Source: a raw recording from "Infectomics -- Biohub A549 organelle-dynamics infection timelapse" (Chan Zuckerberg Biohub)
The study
Live human A549 lung adenocarcinoma cells carrying fluorescent reporters were imaged in 3D over time on Mantis, a combined label-free and light-sheet fluorescence microscope, with and without virus. With this marker pair, four fields of uninfected cells (well B1) and four of cells given dengue virus at MOI 5 (well B2) were filmed.

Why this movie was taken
It is one of the four uninfected control fields; no virus or vehicle was added. Fields of one well can overlap, so they are not independent replicates. Top panel: fluorescence, green = H2B (nucleus), magenta = CAAX (plasma membrane). Bottom panel: label-free phase of the same field, a single plane. There are 125 frames, 10 min apart, from 3 h to 23.67 h after the plate's other wells were infected (taking the archive's 'hours post perturbation' as the first frame). Scale 0.191 µm per pixel. Fluorescence is a projection that may not span the cells' whole depth, reduced in size and shown with gamma 0.7 and fixed contrast; the brightest parts can saturate. Bleaching, drift and focus were not corrected. No channel shown reports infection. The recording was not chosen for its content and may be uneventful.

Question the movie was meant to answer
How do the nuclei, plasma membranes and overall shape and behaviour of uninfected A549 cells look over about 21 h of imaging, as a baseline for the dengue-infected well?

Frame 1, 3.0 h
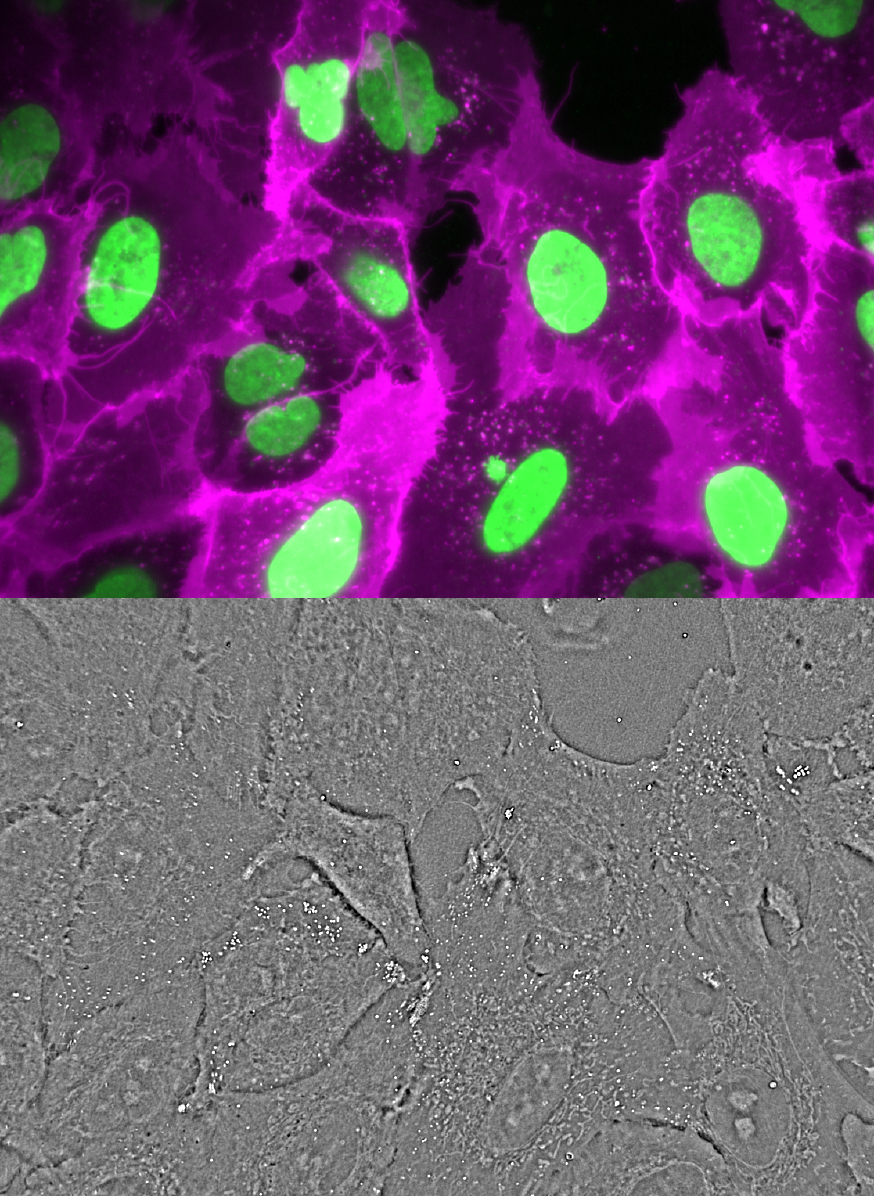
These are A549 cells, a tumour line of alveolar epithelial origin, which spread as a flat sheet, crawl, make loose contacts and divide roughly once a day in culture. H2B is built into nucleosomes, so its reporter shows chromatin and would reveal mitosis or the condensation of dying cells. The lipid-modified CAAX tag sits in the inner leaflet of the plasma membrane and brightens where membranes fold or overlap. With no virus added, this field sets how much movement, division and death occurs before any change is blamed on dengue.

The cells are now in a nearly confluent interphase sheet with a few bare gaps. Their ruffled, finely spiked borders and thin fibres suggest active edges and neighbours sliding over one another, while CAAX puncta around the nuclei are probably endosomes. Nuclei are mostly smooth ovals with nucleoli, clearest in phase, and none shows mitotic chromosomes. Brightness varies widely, probably reflecting reporter expression more than DNA content: one elongated cell has a nucleus with nucleoli in phase but no H2B signal, so missing H2B alone does not mean a missing nucleus.

The baseline is already irregular: one nucleus is lobed, another bulges sideways, and a small knobbly H2B body beside an elongated nucleus may be a micronucleus or engulfed chromatin. Two pairs of nuclei lie closely side by side, but a CAAX line runs between the members of each pair, so they more likely belong to adjoining, overlapping cells than to binucleate ones. Such nuclear defects are common in aneuploid tumour lines and cannot signal infection here.

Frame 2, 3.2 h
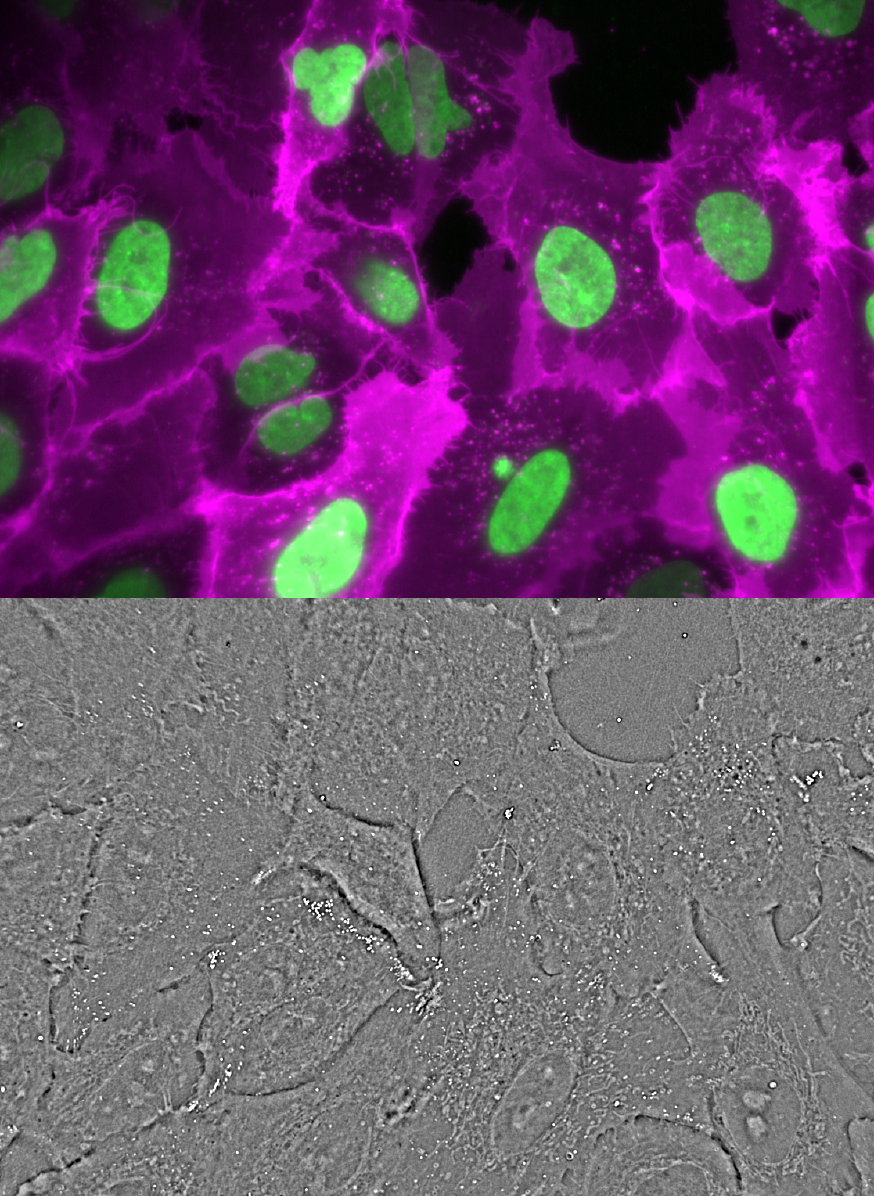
The sheet stays in interphase, and the main activity is at the cell edges. Over ten minutes, lamellipodia and ruffles are remade while the cell bodies hardly move relative to one another, a timescale that suits actin-driven protrusion. One cell pushes a blunt lobe into the large bare gap where its margin had been smooth. Beside the nucleus of the cell at that gap's opposite edge, a narrow ruffled rim is replaced by a broad CAAX-bright patch inside the border. This is probably overlapping membrane, either a neighbour's lamella sliding across or the cell's own edge folding back. The strongly CAAX-positive cell also has a blunter front, and the smaller gap changes outline without closing.

No nucleus condenses or enters mitosis. The shared shift of all nuclei is drift, and their general H2B dimming more likely reflects bleaching or focus than chromatin change. The knobbly H2B body keeps its place beside the elongated nucleus, so it is a persistent structure; the paired nuclei also remain together.

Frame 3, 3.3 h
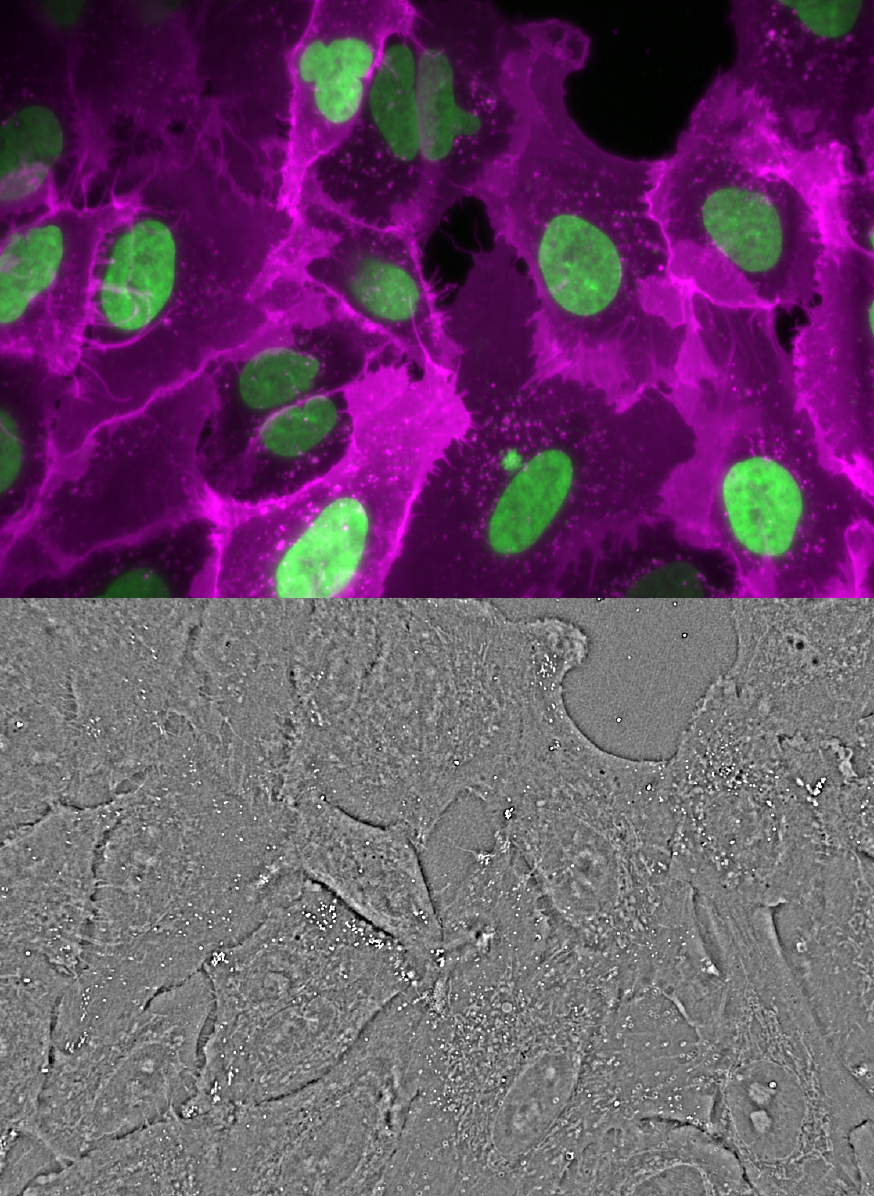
The sheet remains in interphase and its edges keep probing, with more neighbours now sliding over one another. The blunt lobe pushed into the large bare gap has spread and curled into a thick, CAAX-bright rim that also stands out in phase. It is probably a ruffling lamella lifting or folding at its tip rather than simple steady advance. A new CAAX-bright patch has formed across the border beneath the round-oval nucleus, probably a neighbour's lamella reaching over or under that cell. The earlier patch inside the adjoining border is still there, which favours sustained overlap over a brief ruffle.

Thin CAAX strands now extend into the smaller gap, which stays open; they could be filopodia or retraction fibres. Membrane folds also cross nuclei at the opposite side of the field, so the CAAX signal there lies above or below the chromatin. No nucleus condenses, and the paired nuclei and knobbly H2B body persist.

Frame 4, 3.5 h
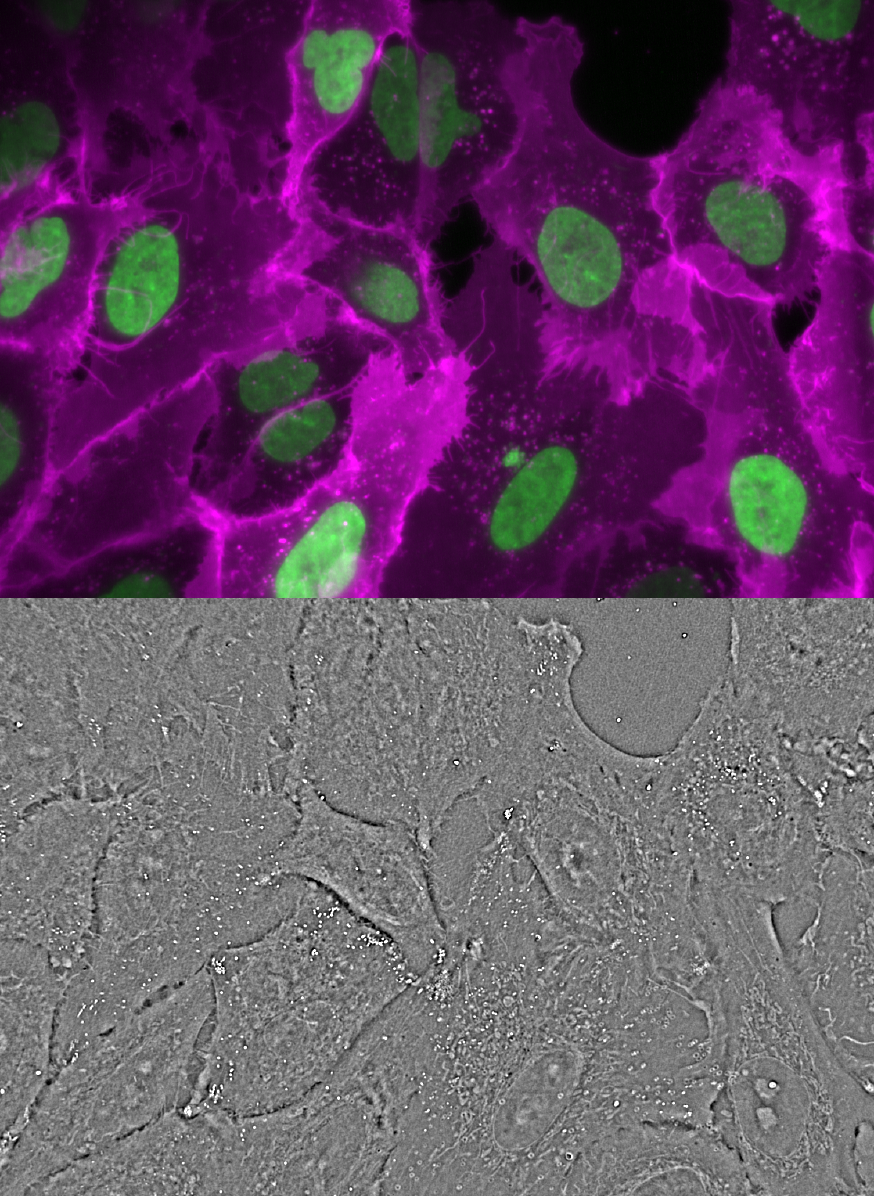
The sheet is still in interphase, and its borders keep turning over while the cell bodies stay put. The strongly CAAX-positive cell now trails or extends long, curved, hair-like processes from its front across the neighbouring thin lamella. The front itself has barely moved, which leans toward filopodia, but retraction fibres remain possible. Beneath the round-oval nucleus, a fairly continuous lamellar margin has broken into spiky lobes, probably because protrusion is continuing at some points while the membrane between them withdraws. The CAAX-bright overlap with the adjoining cell persists, so that contact outlasts a single ruffle.

At the large gap, the curled rim has collapsed into a smaller, flatter tip, which supports a transient ruffle rather than advance. The smaller gap narrows slightly but stays open, with fine strands spanning it, and a small opening beside it has widened. On the opposite side, fewer membrane strands cross the brightly H2B-positive oval nucleus, but one long curved strand from its neighbour's border still loops over it, as it has since 3.0 h; that process turns over more slowly than the ruffles.

No nucleus enters mitosis or condenses, and the paired nuclei and knobbly H2B body persist.

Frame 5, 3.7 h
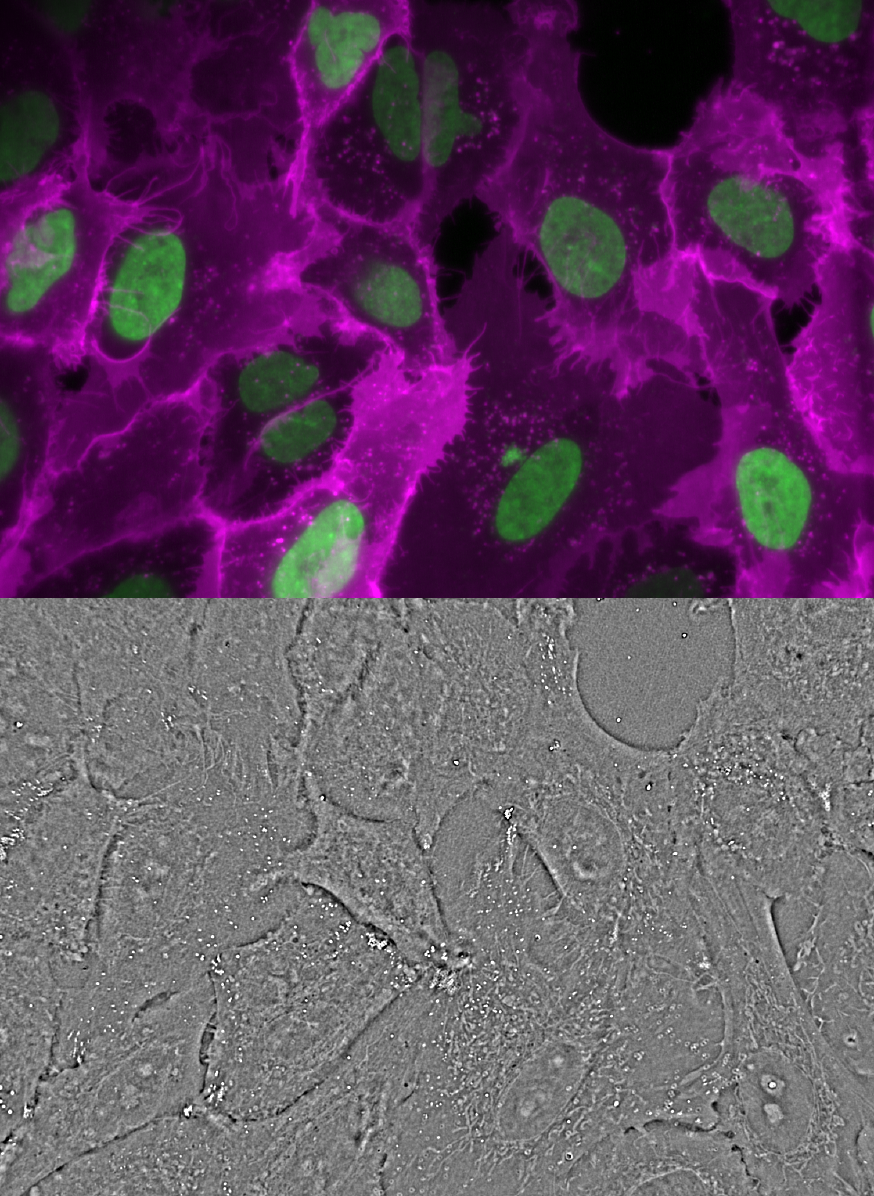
The sheet is still in interphase, but its thin margins are now mostly withdrawing. The smaller gap has widened, and the thin lamella reaching toward it from the cell with the elongated nucleus has become a ragged tongue flanked by openings. Fine CAAX strands still cross these openings, so they are probably retraction fibres left where adhesions held as the edge pulled back. Tiny slits also open along this lamella's far margin, while the nucleus holds its place, so the periphery is being remodelled without the cell migrating.

The strongly CAAX-positive cell has lost most of its long, curved processes, leaving one shorter hair and many small spikes. Loss within ten minutes while the front stays put favours filopodia that extend and retract over retraction fibres. The CAAX-bright overlap beside the round-oval nucleus persists. Near the opposite side, one straight border has become a thinner, wavy strand, probably through slackening or rearranged overlap.

No nucleus condenses or enters mitosis; the knobbly H2B body and paired nuclei remain.

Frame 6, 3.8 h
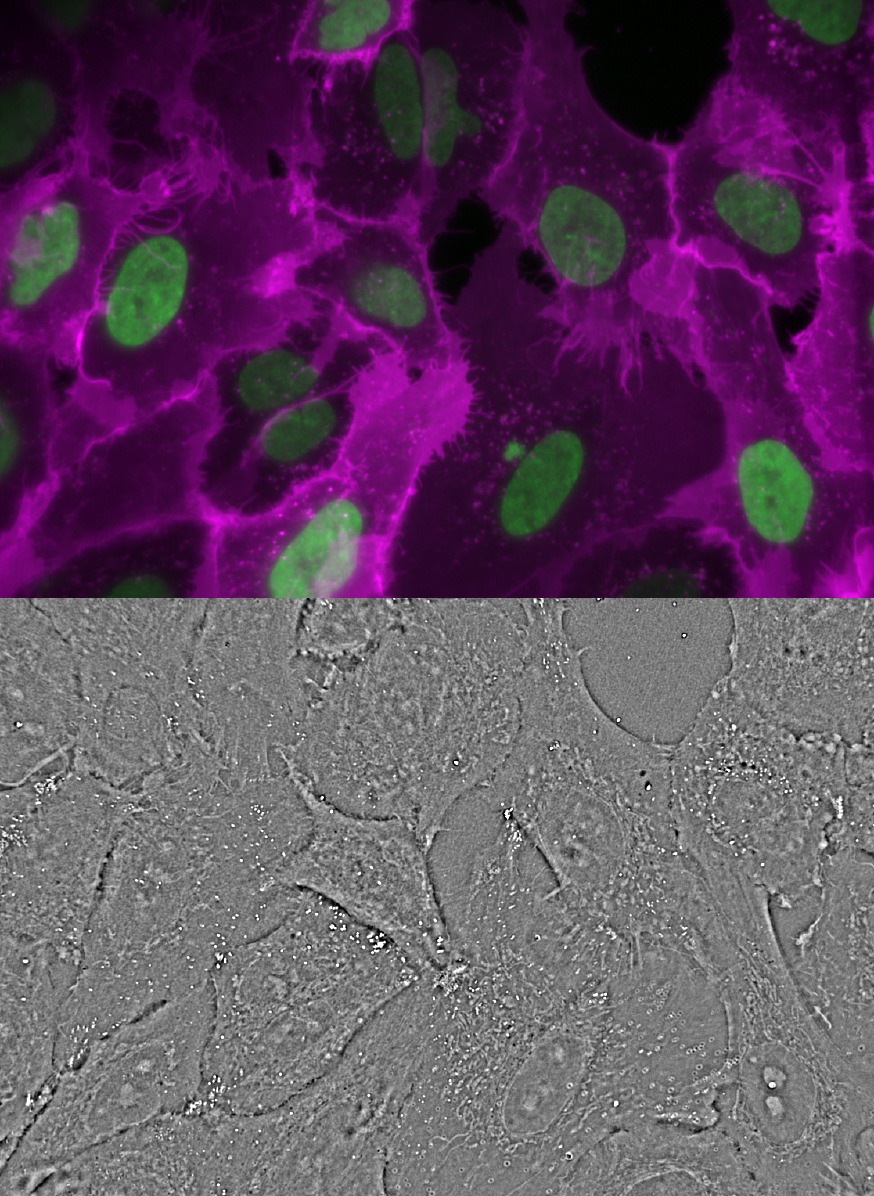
One cell has now translocated its body, while its neighbours still only remodel their edges. The cell with the lobed nucleus, beside the upper pair of nuclei, withdraws its long rear margin and shifts toward the field edge, its nucleus moving by roughly a third or more of its own length. A short, CAAX-bright, ruffled rear replaces the straight border, and phase shows the same displacement. So fast a shift suits release of rear adhesions followed by actomyosin recoil, though neither is labelled. Bright membrane remnants along the vacated border are probably retraction fibres or the neighbour's newly exposed edge.

Beneath the round-oval nucleus, the lamella withdraws further into long spikes, while the openings in the ragged tongue by the smaller gap enlarge. Elsewhere, the curved fold below the brightly H2B-positive oval nucleus opens into a broad membrane overlap, and a membrane finger reaches over one of the lower paired nuclei. Protrusion and withdrawal therefore coexist.

No nucleus condenses or enters mitosis.

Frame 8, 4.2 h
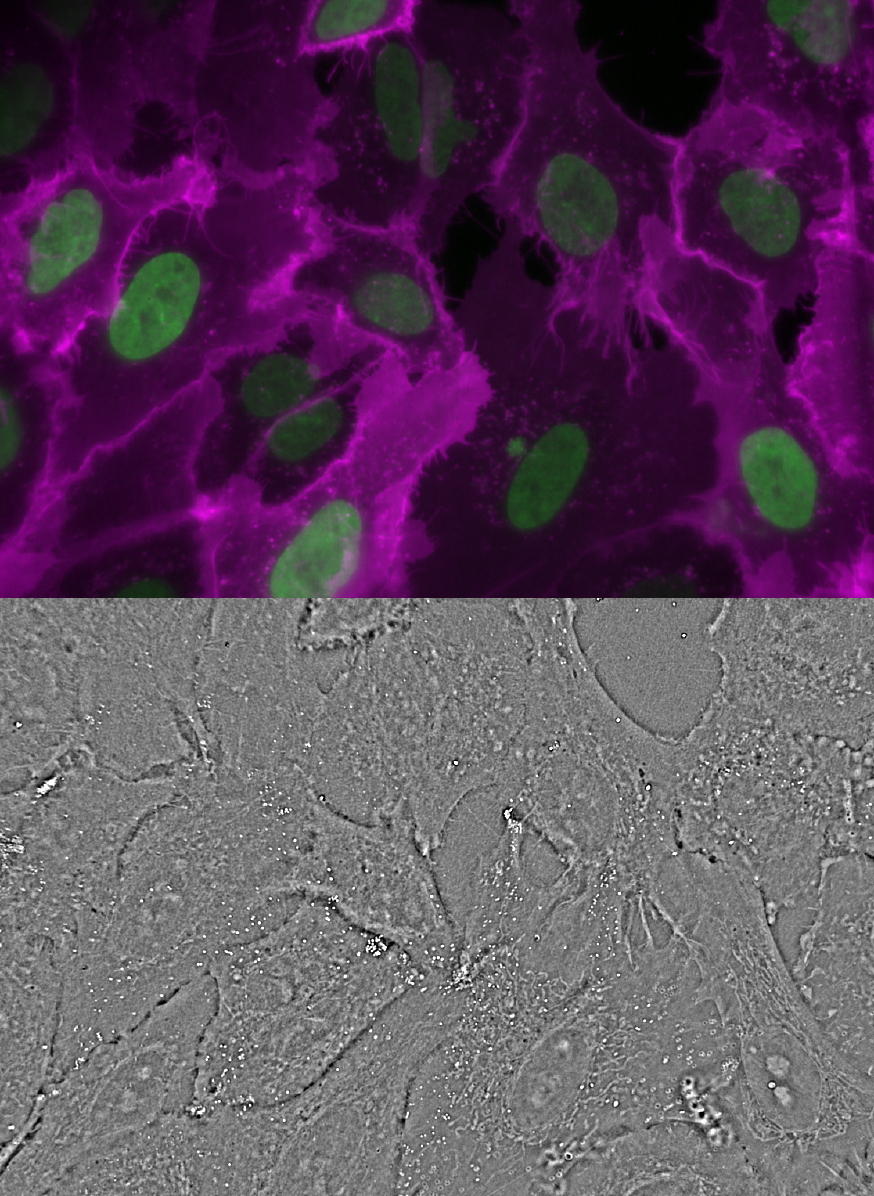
The cell with the round-oval nucleus is now moving toward the large gap and pulling up its rear. Its nucleus shifts by roughly a quarter of its length relative to neighbours, while the spiky lamella behind it shrinks. The long-lived CAAX-bright overlap collapses into a narrow stalk with branching strands, also visible in phase. Because it withdraws with this rear, the patch was probably this cell's own lamella lying over its neighbour. The strands look like retraction fibres held at residual adhesions, with contractility probably pulling the rear in, though neither is labelled.

The cell left of the brightly H2B-positive oval nucleus also retracts its lower margin as its nucleus moves slightly toward that neighbour. The broad overlap there is gone by 4.0 h, so that contact was brief. In contrast, the strongly CAAX-positive cell's front advances slightly in both steps. At the large gap, a rounded lobe appears and is lost within twenty minutes, another short-lived protrusion. No nucleus enters mitosis or condenses.

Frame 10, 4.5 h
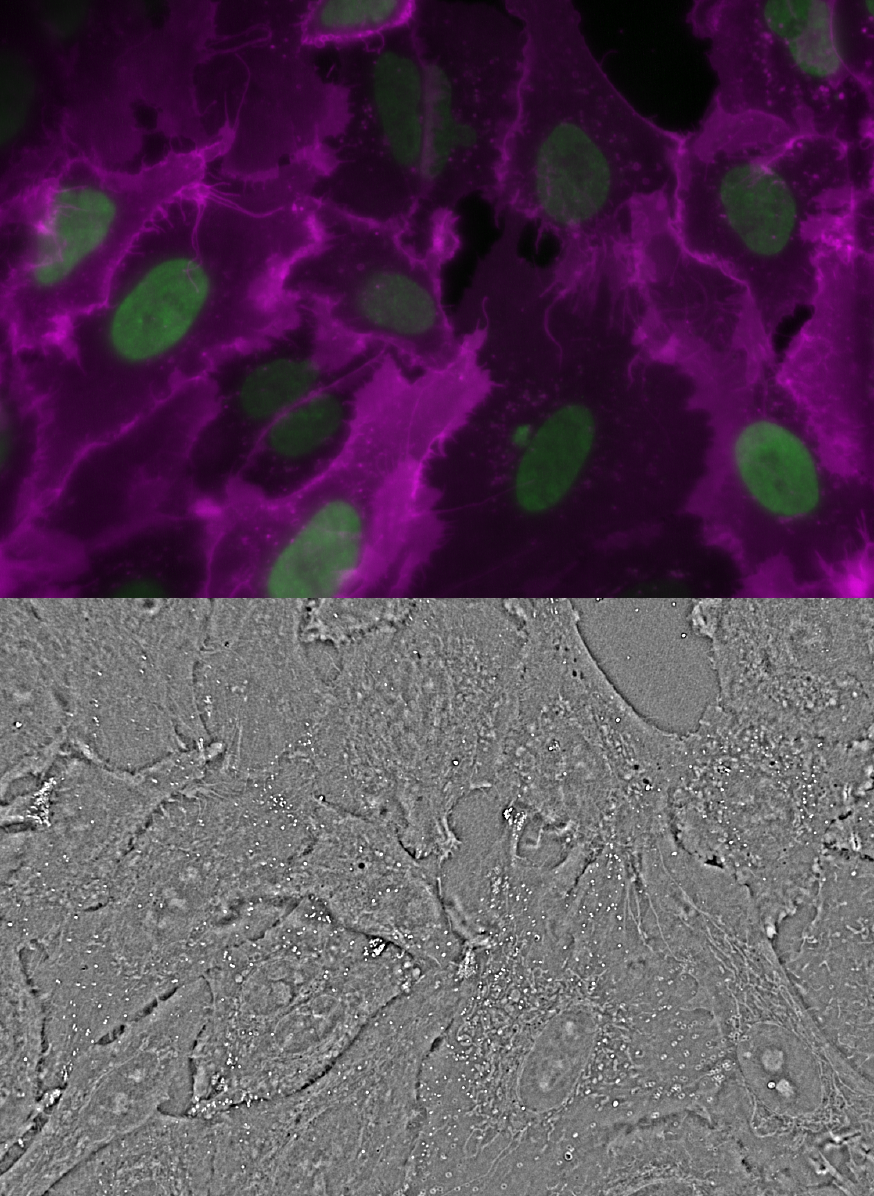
The cell left of the brightly H2B-positive oval nucleus is now pressing over that neighbour. Its compact, ruffled tip unfolds into a longer lamella, while its border sends out long, curved CAAX hairs by 4.3 h and more by 4.5 h, some crossing the neighbour's nucleus. Its own nucleus shifts a little further the same way, so the new hairs on the advancing side are more likely filopodia than retraction fibres.

The cell with the round-oval nucleus keeps moving toward the large gap. Its rear thins to a few fine strands and the narrow stalk frays, which supports continued rear release; phase also shows long, thin tethers, although fluorescence is softer at 4.5 h and probably exaggerates the fading.

The strongly CAAX-positive cell's front stops advancing and becomes notched between pointed remnants, suggesting local withdrawal between attached points. A new CAAX-bright ruffle enters the smaller gap and narrows it. No nucleus condenses or enters mitosis, and the knobbly H2B body stays beside its nucleus.

